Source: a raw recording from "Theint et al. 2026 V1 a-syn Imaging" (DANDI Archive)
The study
Thy1-jRGECO1a mice were injected in primary visual cortex (V1) with alpha-synuclein pre-formed fibrils, which seed aggregates, or a control solution, then imaged awake through a cranial window over the following months. The authors ask how cortical alpha-synuclein pathology affects spontaneous and visually evoked neuronal activity.

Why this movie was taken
It is one of many recordings, not chosen for its content, and may be uneventful. Awake head-fixed mouse 649, upper layers of V1, 1 month after injection; fibrils or control is not stated. Two-photon imaging of jRGECO1a, a red calcium indicator that brightens when neurons and their processes fire; it does not report aggregates. Left: fluorescence. Right: same field, rise above each pixel's 30th percentile (dF/F, black 0%, white +89%); faint flickering grain is photon noise. By protocol, gratings in one of 8 directions drifted for 1 s, with 3 s of gray between, shown to the opposite eye; onsets and directions are not in the file. Clip 0 to 59.6 s, 150 frames 0.4 s apart, each averaging 4 raw frames (10 Hz), an excerpt. Pixels 1.1 µm. Rigidly aligned; motion in depth and bleaching uncorrected; smoothed; possibly rotated or mirrored.

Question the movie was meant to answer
Which cells or processes, if any, change in calcium signal during grating presentation, when, where and how often?

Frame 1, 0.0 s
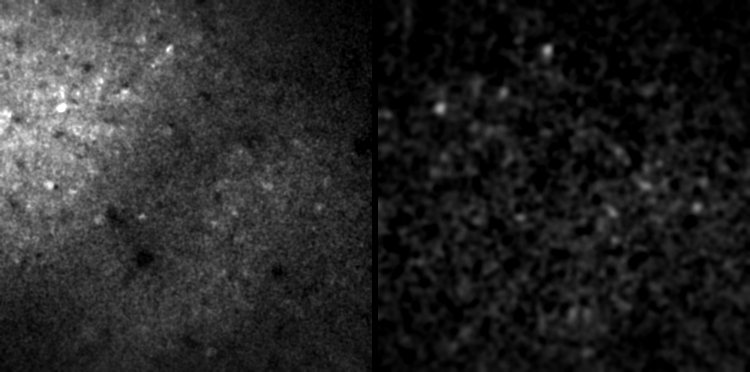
The field lies in the upper layers of mouse V1, where Thy1-driven jRGECO1a labels mainly excitatory pyramidal neurons. Their cell bodies sit within neuropil, a felt of dendrites and axons. When a neuron spikes, voltage-gated channels admit calcium, which binds the indicator and brightens it; the signal then fades as calcium is cleared. This indicator is fast: in anesthetized V1 of such mice its signal halves within 0.11 to 0.18 s after the last response peak [PMC6181368], so much of a rise can be lost between frames 0.4 s apart. In healthy V1, many of these cells prefer a narrow range of grating directions, so each stimulus should recruit a sparse subset. The study asks whether alpha-synuclein pathology alters this activity, though this animal's treatment is not given.

At this moment the population is mostly quiet. Calcium is clearly raised at only a few compact sites, the strongest two within or beside the brighter neuropil, with weaker ones scattered elsewhere. They are about 10 µm across or a little more after smoothing, so they could be small somata or thick dendrites cut in cross-section. The neuropil shows no strong shared rise. Its uneven resting brightness probably reflects expression, depth or optical access rather than firing, and the dark round gaps are probably vessels or unlabelled cell bodies. One frame cannot show whether these sites are rising or decaying, or whether a grating is on.

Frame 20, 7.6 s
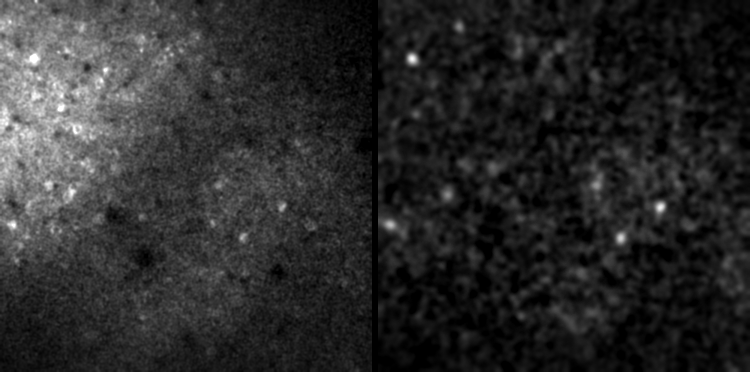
A small, changing set of neurons fires in brief bursts, and twice a larger group on the dimmer side joins in. One cell in the brighter neuropil, the repeating cell, raises its calcium at 2.0 s, is strongest at 2.4 s, has largely decayed by 4.0 s, is quiet at 5.2 s, rises again from 5.6 to 6.4 s and is back near baseline by 7.6 s. On the dimmer side, several cells rise together at 2.8 s; one of them is active again at 4.0 s, silent at 5.2 and 6.4 s, and strong at 7.2 s.

The widest event is at 7.2 s. At least five small sites on the dimmer side fire at once, and the neuropil around them brightens by about a quarter, against less than a tenth in the brighter neuropil. So uneven a rise is better explained by local synaptic and dendritic activity than by a field-wide brightness change. By now the patch has faded, two of its cells are still raised, and a cell in the brighter neuropil is the strongest.

The repeating cell's two rises, roughly 4 s apart, fit the grating cycle, as do the group events at 2.8 and 7.2 s, but two events cannot yet separate visual drive from spontaneous firing.

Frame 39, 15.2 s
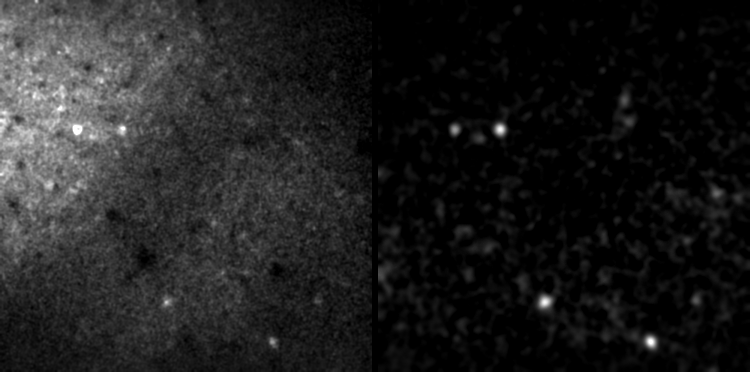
The repeating cell in the brighter neuropil fires again at 10.0 s and from 13.6 to 14.8 s, making four rises about 4 s apart since 2.4 s. It has partly decayed now. A rhythm this close to the grating cycle already favours visual drive, though onset times are not known.

Other neurons keep firing in small, changing groups. The sites active at 7.6 s have mostly faded by 8.8 s, while several cells, most of them in the brighter neuropil, respond strongest at 8.4 s, roughly 2 s after the repeating cell's peak and so perhaps after a grating ends. Two more cells in the brighter neuropil burst strongly at 11.6 s, one of them still active at 12.0 s, and one on the dimmer side at 12.4 s.

Recruitment then widens: a dimmer-side cell peaks at 14.0 to 14.4 s and is silent by 15.2 s, while three other sites are now strong, one of them faintly active at 14.0 s. This staggering could reflect different tuning, different response delays or spontaneous firing.

The two strongest sites at 14.0 s appear as rings, one at rest and one while active, as cytosolic indicator excluded from a nucleus would; these are therefore probably somata rather than dendrites.

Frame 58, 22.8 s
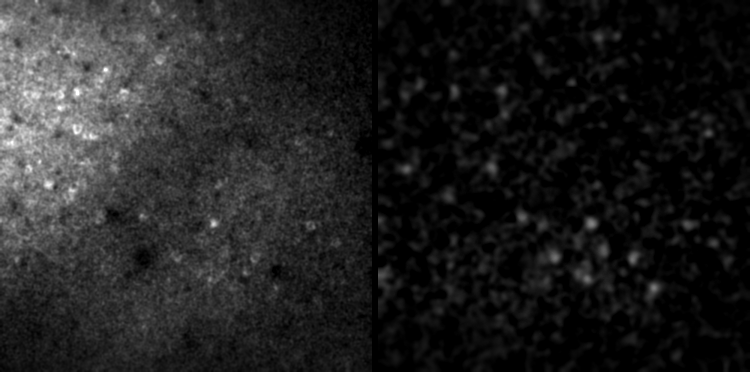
The repeating cell fires on two further cycles, which makes visual drive its likeliest cause. Its calcium rises at 17.6 s, is strongest at 18.0 to 18.4 s, is weak at 19.2 s and near baseline at 20.4 s, then rises at 21.6 s, peaks at 22.0 s and has faded now. That is six consecutive rises about 4.0 s apart, the interval from one grating to the next. If directions changed between them, the cell is probably broadly tuned.

Other cells join only some cycles, as selective or spontaneous firing would produce. At 18.0 to 18.4 s, with the repeating cell, two dimmer-side cells fire strongly and one at the lower edge of the field joins them. One of these, near the middle of the dimmer side and also active at 2.8 s, subsides and then peaks again at 20.4 s, silent by 21.6 s. Two cells near the repeating one become active at 21.2 to 21.6 s, then subside.

Many modest sites light up at 19.2 s, when the whole field is slightly brighter, so a shared change probably contributes. A different cluster of weak sites appears on the dimmer side now while the field is at its usual level, so weak firing in several cells is possible.

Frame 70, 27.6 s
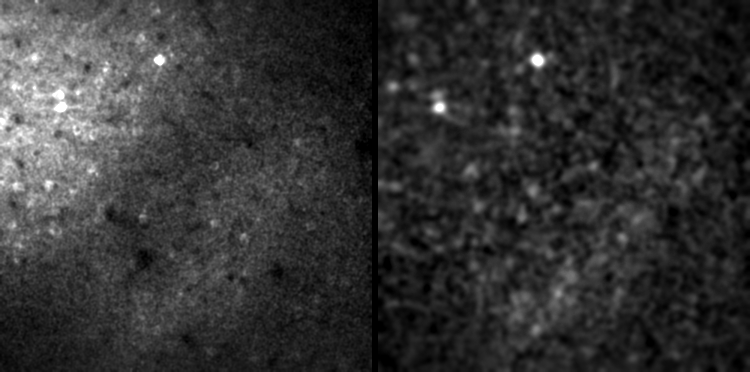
Strong calcium rises return in a few neurons of the brighter neuropil, partly on the established rhythm. The repeating cell fires at 25.6 to 26.4 s, its seventh rise in succession about 4 s apart. A cell nearer that neuropil's edge, a ring at rest at 22.8 s, is active at 23.6 s, near baseline from 24.4 to 26.0 s, rises again at 26.8 s and is stronger now. Its two events are also about 4 s apart, but they come 1 to 2 s later in the cycle, so it may respond late or after the grating ends. Another cell in the brighter neuropil is newly bright now. On the dimmer side, a cell peaks at 26.8 to 27.2 s and is already weak.

Background lifts are of two kinds. At 26.8 s the dimmer-side neuropil rises by about a sixth and the brighter neuropil by much less, in the patch that brightened at 7.2 s, which favours local input to dendrites and axons. At 25.2 s and now the lift is nearly uniform, about 14% everywhere, so it could be shared input, movement or a change in overall brightness.

The weak cluster of 22.8 s had mostly faded within 0.4 s and was gone within 0.8 s. This indicator can fall that fast, so the loss does not separate movement from an end to firing.

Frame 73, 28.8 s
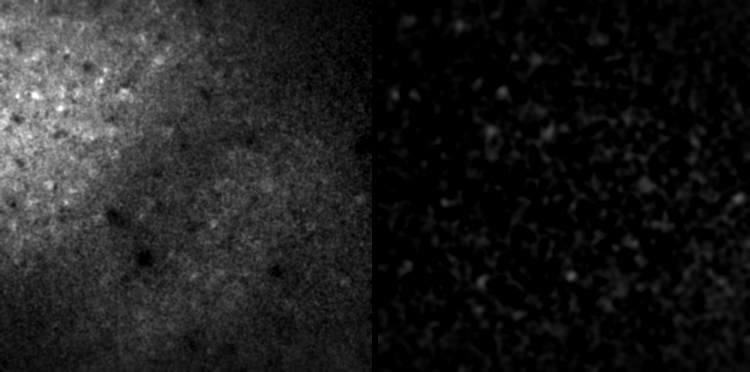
The active neurons fall back towards rest at different rates. Of the two strongest cells in the brighter neuropil, one loses most of its signal by 28.0 s, while the edge cell stays high at 28.0 s, is still clearly raised at 28.4 s and is near baseline only now. Because this indicator can halve in under 0.2 s [PMC6181368], the fast loss fits an ordinary end to spiking, and the slow one means the edge cell probably kept spiking for about a second.

Meanwhile, a few cells respond late: one on the dimmer side is raised at 28.0 and 28.4 s, and another at its edge and a third in the brighter neuropil both peak at 28.4 s. All are weak or nearly gone now.

The background also falls across the whole field, by about a tenth since 27.6 s. Shared neuropil input could be subsiding, though a change in depth or overall brightness would look the same. The repeating cell last rose at 25.6 s, so by its rhythm this lull comes late in the cycle, when a gray screen would be expected; the timing is inferred, not recorded.

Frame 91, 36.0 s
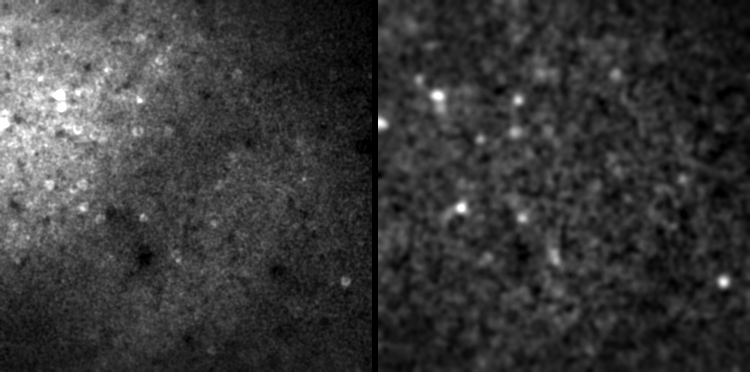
The repeating cell fires on two more cycles, and other neurons join in changing groups. Its calcium peaks at 30.0 s, is quiet at 31.2 and 32.4 s, is weakly raised at 33.6 s, when it shows a ring of cytosolic indicator, and peaks again at 34.0 s. These are its eighth and ninth rises about 4 s apart, so a grating-driven response is now the best reading.

The edge cell, which also fired at 23.6 and 27.6 s, starts at 31.2 s and stays high through 32.4 s before declining, so it probably spikes for more than a second, again starting later in the cycle than the repeating cell. A dimmer-side cell equally strong at 31.2 and 31.6 s has nearly faded by 32.4 s. The edge cell is a ring at rest now, which supports a soma.

At 34.8 to 35.2 s several cells on the dimmer side respond; the strongest of these is silent now, when others take over, mostly in the brighter neuropil but also a ring-shaped soma far across the field, which was already strong at 35.6 s.

The whole field also brightens now, by about 14% and nearly evenly. Shared input, movement or overall brightness could cause that, and it inflates the weakest rises, but the strong ones stand well above it.

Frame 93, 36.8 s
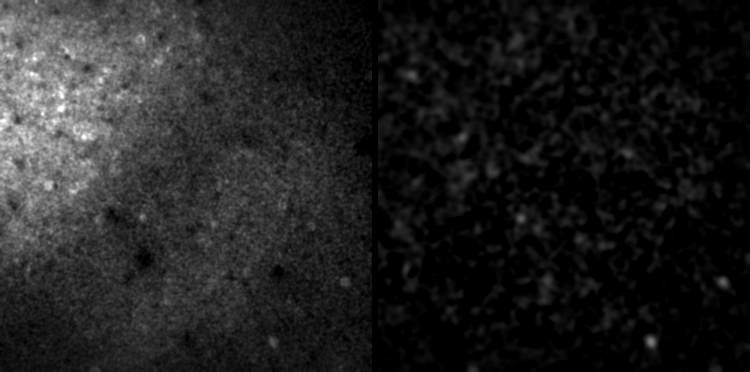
The active group of 36.0 s collapses within 0.4 s, which this indicator is fast enough to show when neurons simply stop spiking. By 36.4 s the strongest cells in the brighter neuropil have lost most of their signal, one of them about 70%, along with the ring-shaped soma far across the field. With a half-decay of 0.11 to 0.18 s reported in such mice [PMC6181368], a loss of this size needs no movement. The background falls too, by about a tenth, as it would if shared input ended or overall brightness dropped.

The pattern of resting cells in the brighter neuropil stays as similar to its average as usual, so no depth shift is evident, though a small one cannot be excluded. The far soma stays weakly raised at the same place, as residual calcium or a few late spikes would leave it.

One dimmer-side cell is newly bright now against the low background. It also fired at 15.6 s and around 32.0 s at the same place, so it is more likely firing again than entering the focal plane. The repeating cell is at rest. Its last peak was at 34.0 s, so this lull comes late in the cycle, as a gray period would.

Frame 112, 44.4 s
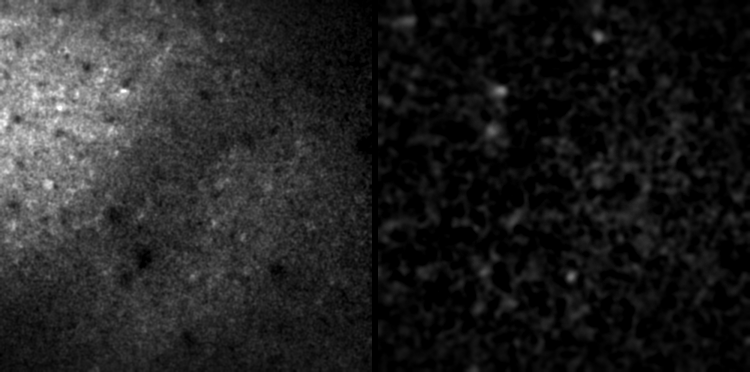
The neurons return to sparse firing, led by the repeating cell. It rises at 37.6 to 38.0 s while the background stays low, is near baseline and visible as a ring by 39.2 s, and rises again, more weakly, at 42.0 to 42.4 s. These are its tenth and eleventh rises about 4 s apart; the smaller size of the last could reflect a less-preferred direction, adaptation or trial-to-trial variation.

Three sites rise weakly at 40.8 s, none by more than about 30%: one in the brighter neuropil, one further out beyond it and one below it on the dimmer side. They are quiet at 42.0 and 43.2 s and are raised together again now, the third least. A repeat after 3.6 s fits successive gratings, although rises this small are close to the noise.

The strongest burst apart from the repeating cell's comes at 42.8 s, in a cell at the upper border of the brighter neuropil. It was already active at 42.4 s and has lost two thirds of its signal by 43.2 s, consistent with spiking that stops and calcium that clears quickly. The field also lifts at 42.4 s by about 13%, fairly evenly, which probably inflates the other weak rises of that moment.

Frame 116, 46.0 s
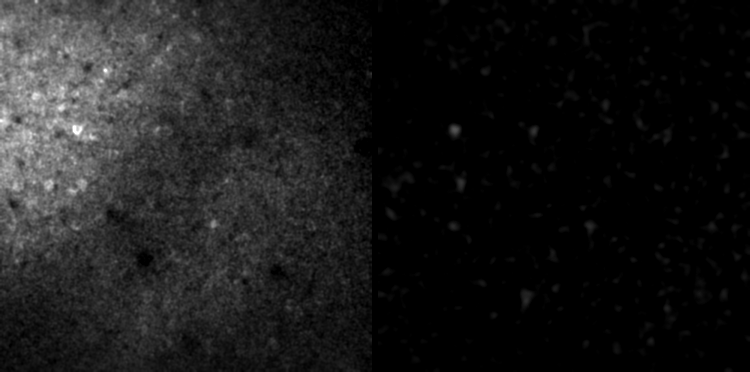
The repeating cell fires again, on schedule, after a brief exchange between small groups. The two cells active near the brighter neuropil's edge at 44.4 s lose most of their signal by 44.8 s, as does the site beyond them, while one dimmer-side cell strengthens and a second appears nearby. Both dimmer-side cells are silent by 45.2 s. These losses are within what the fast indicator allows when spiking ends, but the unequal time courses caution against reading the 44.4 s responses as one shared event.

At 45.6 s the repeating cell, near rest 0.4 s earlier, rises sharply, with weaker sites around it. It is still raised now, as an open ring of cytosolic indicator, so it is a spiking soma. This is its twelfth rise in a row about 4 s apart, so a grating most likely drove it even though onsets are not recorded. The rest of the field dims at the same time, to about 8% below average, so a shared brightening cannot explain the rise. The dimming itself could be less shared input, a brightness change or movement.

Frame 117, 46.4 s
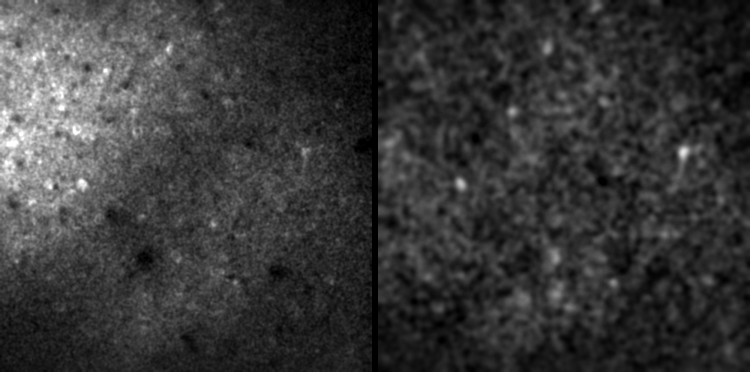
The whole field brightens within 0.4 s, from about 8% below its average to 13% above, and by nearly the same proportion in the brighter, dimmer and darkest parts. An even change like this could be shared input to the neuropil, movement or a change in overall brightness. The resting cell pattern is slightly less like its average than usual, so some movement is plausible, but the vessel-like gaps keep their shape.

Two structures rise well above that shared lift. A cell near the lower edge of the brighter neuropil, only weakly raised at 46.0 s, is now much stronger at the same spot and probably spiking. Far out on the dimmer side, a compact body and the thin process running from it become visible together. The body was also active at 8.4 and 9.6 to 10.8 s, so this is more likely calcium rising in a known soma and its dendrite, or in a branching dendrite, than a structure newly brought into focus, though the lift may help reveal the process.

The repeating cell, which burst at 45.6 s, has sunk to background level while its ring remains, dimmer. Falling against a rising background fits the end of its spiking.

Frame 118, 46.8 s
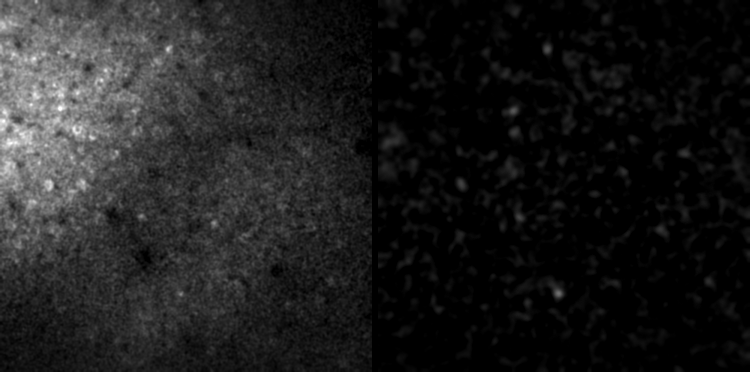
The shared lift of 46.4 s is gone within 0.4 s and most of the field sits about 4% below its average. A fall, rise and fall in about a second, even across the field, could come from shared input, movement or overall brightness; the movie records neither the animal's behaviour nor the excitation power.

The compact body and thin process far out on the dimmer side fade together, leaving only a faint trace. A soma and dendrite that stopped spiking just after 46.4 s could lose most of their signal in this time with so fast an indicator, so their loss does not by itself point to focus. The strong cell near the lower edge of the brighter neuropil also dims but stays above its surroundings, as residual calcium after a burst would.

On the lower dimmer side, a diffuse patch has become a small, sharp spot, now the strongest rise. A site there was also active from 26.8 to 27.6 s, so it is probably a cell firing again. The repeating cell's burst is over, and this is only about 1 s after it began, so the quiet cannot be read as a long gray period.

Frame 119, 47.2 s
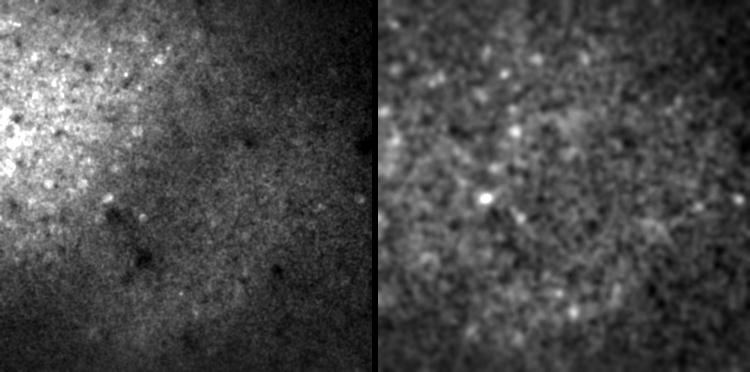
The largest shared lift of the movie so far arrives within 0.4 s, and one neuron stands out far above it. The whole field rises to about 24% above its average, by 21 to 26% in the brighter, lower and darkest parts alike. The probable vessels at the lower edge of the brighter neuropil keep their outline, so they give no sign of refocusing. The resting cell pattern does match its average less well than in any earlier frame, so movement may contribute, alongside shared neuropil input or overall brightness.

The outlier is a compact body beside those vessels, indistinct at 46.8 s and now the strongest rise, about 55% above its surroundings. The same body rose at 30.4 s and decayed over the next second, so it is probably a real cell bursting again rather than one newly in focus. Several sites across the brighter neuropil are also raised, partly through the shared lift, and a small spot appears far out on the dimmer side.

The sharp spot of 46.8 s still exceeds its surroundings, but less conspicuously against the lift. The repeating cell is at rest, so the strong burst falls between its expected responses and may be a late or spontaneous one.

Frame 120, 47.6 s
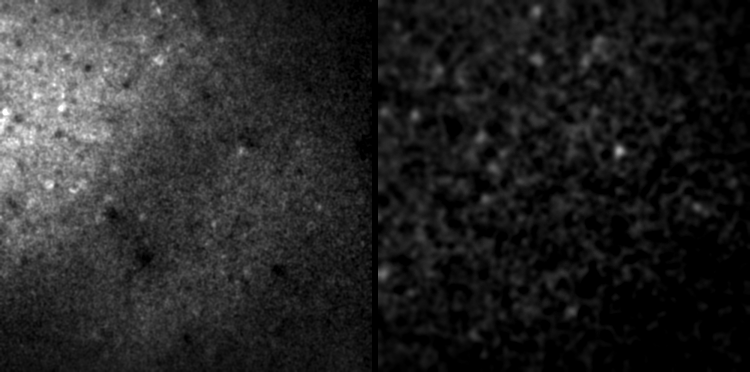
The shared lift of 47.2 s is gone within 0.4 s, and the neurons raised with it fall back. Field-wide brightness has now alternated over four successive frames. The resting cell pattern at 47.6 s is no more like that of 46.8 s than of 47.2 s, and the vessel-like gaps keep their outline, so there is no sign of the tissue swinging between two depths. Movement, perhaps from running or grooming, remains possible, as do shared input and changing excitation.

The compact body beside the vessels falls from the strongest rise to about a third of it. That is the size of loss expected within 0.4 s for this indicator once spiking stops [PMC6181368], so a brief burst explains it without a change of focus.

Against the low background, a small body beside a dark gap on the dimmer side is newly the strongest rise, with a sudden onset. It also fired at 8.0 and 12.4 s at the same place, so it is probably a neuron active again. Its three events do not share one position in the 4 s cycle as the repeating cell's do, so it may be spontaneously active or driven by only some gratings.

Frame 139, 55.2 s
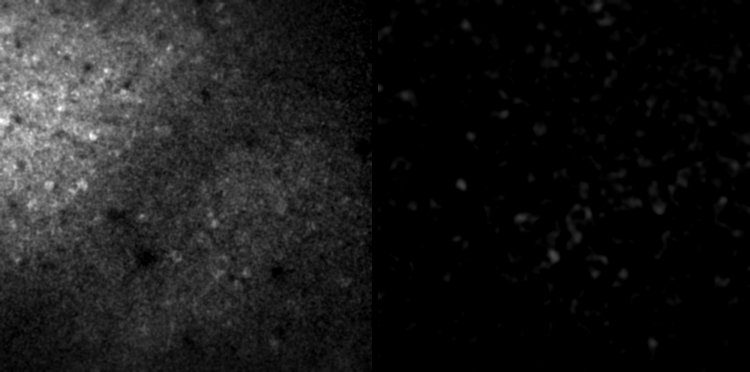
The repeating cell fires on two more cycles, and a neighbour near the lower edge of the brighter neuropil gives the strongest separate response. The repeating cell peaks at 50.0 s, is at baseline by 51.2 s, stays quiet at 52.8 s and responds again, more weakly, at 54.0 s. These are its thirteenth and fourteenth rises about 4 s apart, so a grating most likely drives it; the varying size could reflect direction or trial-to-trial variation.

The edge cell does not simply follow it. It begins to rise at 49.2 s and is already strong at 49.6 s, before the repeating cell peaks, drops to baseline at 50.4 s, and bursts again to its largest level at 51.2 s, when the background is about a tenth low and the repeating cell is silent. These opposite changes favour real spiking. It is quiet at 52.8 and 54.0 s and only weakly raised now, so its link to the cycle is unconvincing.

Other cells burst outside that pair: one in the upper part of the brighter neuropil strongly at 48.4 s, two at 48.8 s during a background lift, and one at the neuropil's far edge at 52.8 s. Now the brighter neuropil is mostly quiet, and only faint patches and rings show on the dimmer side.

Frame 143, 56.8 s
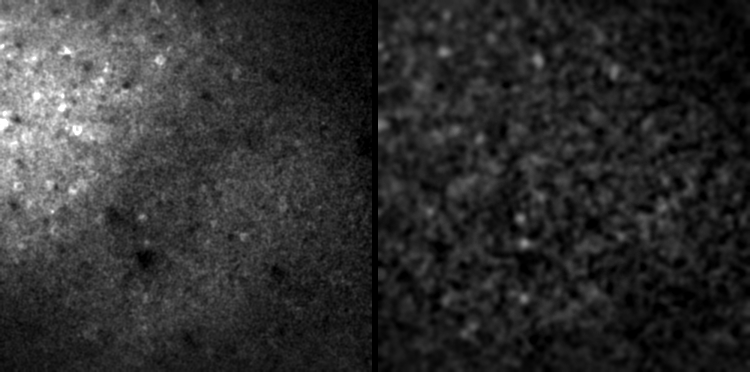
One soma fires far out on the dimmer side, and then a lift sweeps the whole field. The soma appears at 55.6 s as a cytosolic ring well above the faint background, stays raised at the same place at 56.0 s and is back near baseline at 56.4 s. It is the far soma that was strong at 35.6 and 36.0 s, so a brief burst followed by calcium clearance is more likely than a cell passing through focus.

Two other sites, one beyond the brighter neuropil and one beside the vessel-like gaps, stay raised from 56.0 s to now despite background changes, which favours sustained calcium.

Between 56.4 s and now the field brightens almost everywhere, by about 14%, and somata in the brighter region stand out more. Their pattern matches its average as well as usual and the vessel-like gaps keep their shape, so movement is not evident; shared input or a change in overall brightness fits as well. The edge cell's weak repeat at 55.2 s is gone by 55.6 s, so it adds little evidence for a grating-linked response there.

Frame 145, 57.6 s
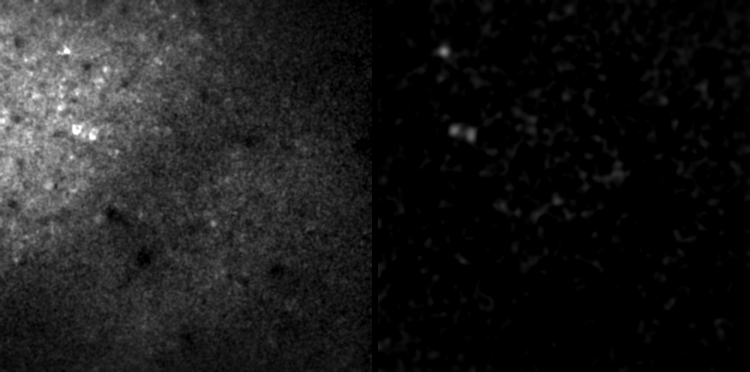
One neuron in the upper part of the brighter neuropil gives a convincing calcium rise that outlasts the background change. It is weakly raised at 56.8 s, strongest at 57.2 s and only partly decayed now, at the same place, while the surrounding neuropil falls well below its earlier level. A shared brightness change cannot explain that, and with so fast an indicator the slow loss suggests that spiking continued past 57.2 s.

Two neighbouring somata then rise together within 0.4 s. One is the repeating cell, already a ring at 56.8 s, now on its fifteenth rise about 4 s apart, though a small one, about 30% above its surroundings. The other becomes distinct only now; it also fired beside the repeating cell at 21.2 to 21.6 s, so the pair may share a visual drive. The vessel-like gaps keep their outline, so focus is not an obvious cause.

Other sites are brief: a second cell near the first appears only at 57.2 s. The site beside the gaps has fallen from its 56.8 s level by then, so its sustained rise has ended. The repeating cell's timing makes a grating likely around now, but the first neuron, which rose before it, need not have followed that grating.

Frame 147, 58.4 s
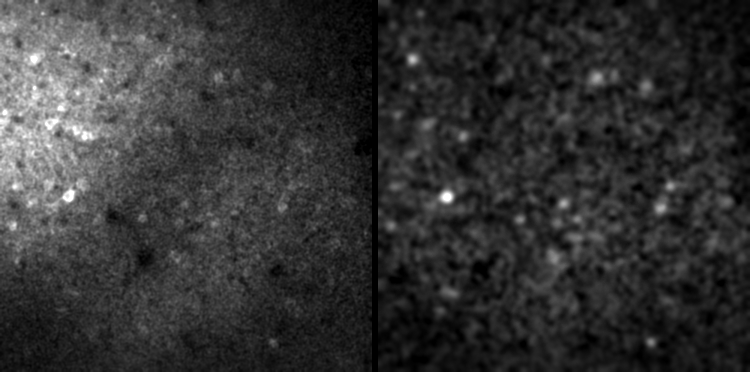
One neuron bursts far above a shared change. The field dims to about 11% below its average at 58.0 s, then brightens to 10% above within 0.4 s, nearly evenly across regions. The cell pattern of this frame resembles the previous one less than adjacent frames usually do, which new activity, movement or both could cause.

The outlier is a ring-shaped soma in the lower part of the brighter neuropil, indistinct at 57.6 and 58.0 s. Its rise is much larger than its neighbours', and the same soma rose at 7.2 s, so a spiking burst is the likeliest reading. Another cell, in the upper part of that neuropil, is raised too. Several small somata on the dimmer side become visible together, some as faint rings; at least one of them also fired at 7.2 s, so weak shared firing is as plausible as a change of focus, and the field-wide lift adds to both.

The neuron that burst at 57.2 s is near baseline by 58.0 s and does not recover with the lift, consistent with calcium clearance. The pair of 57.6 s also stays weak, although both rings were visible at 58.0 s, so loss of focus does not readily explain their fall.

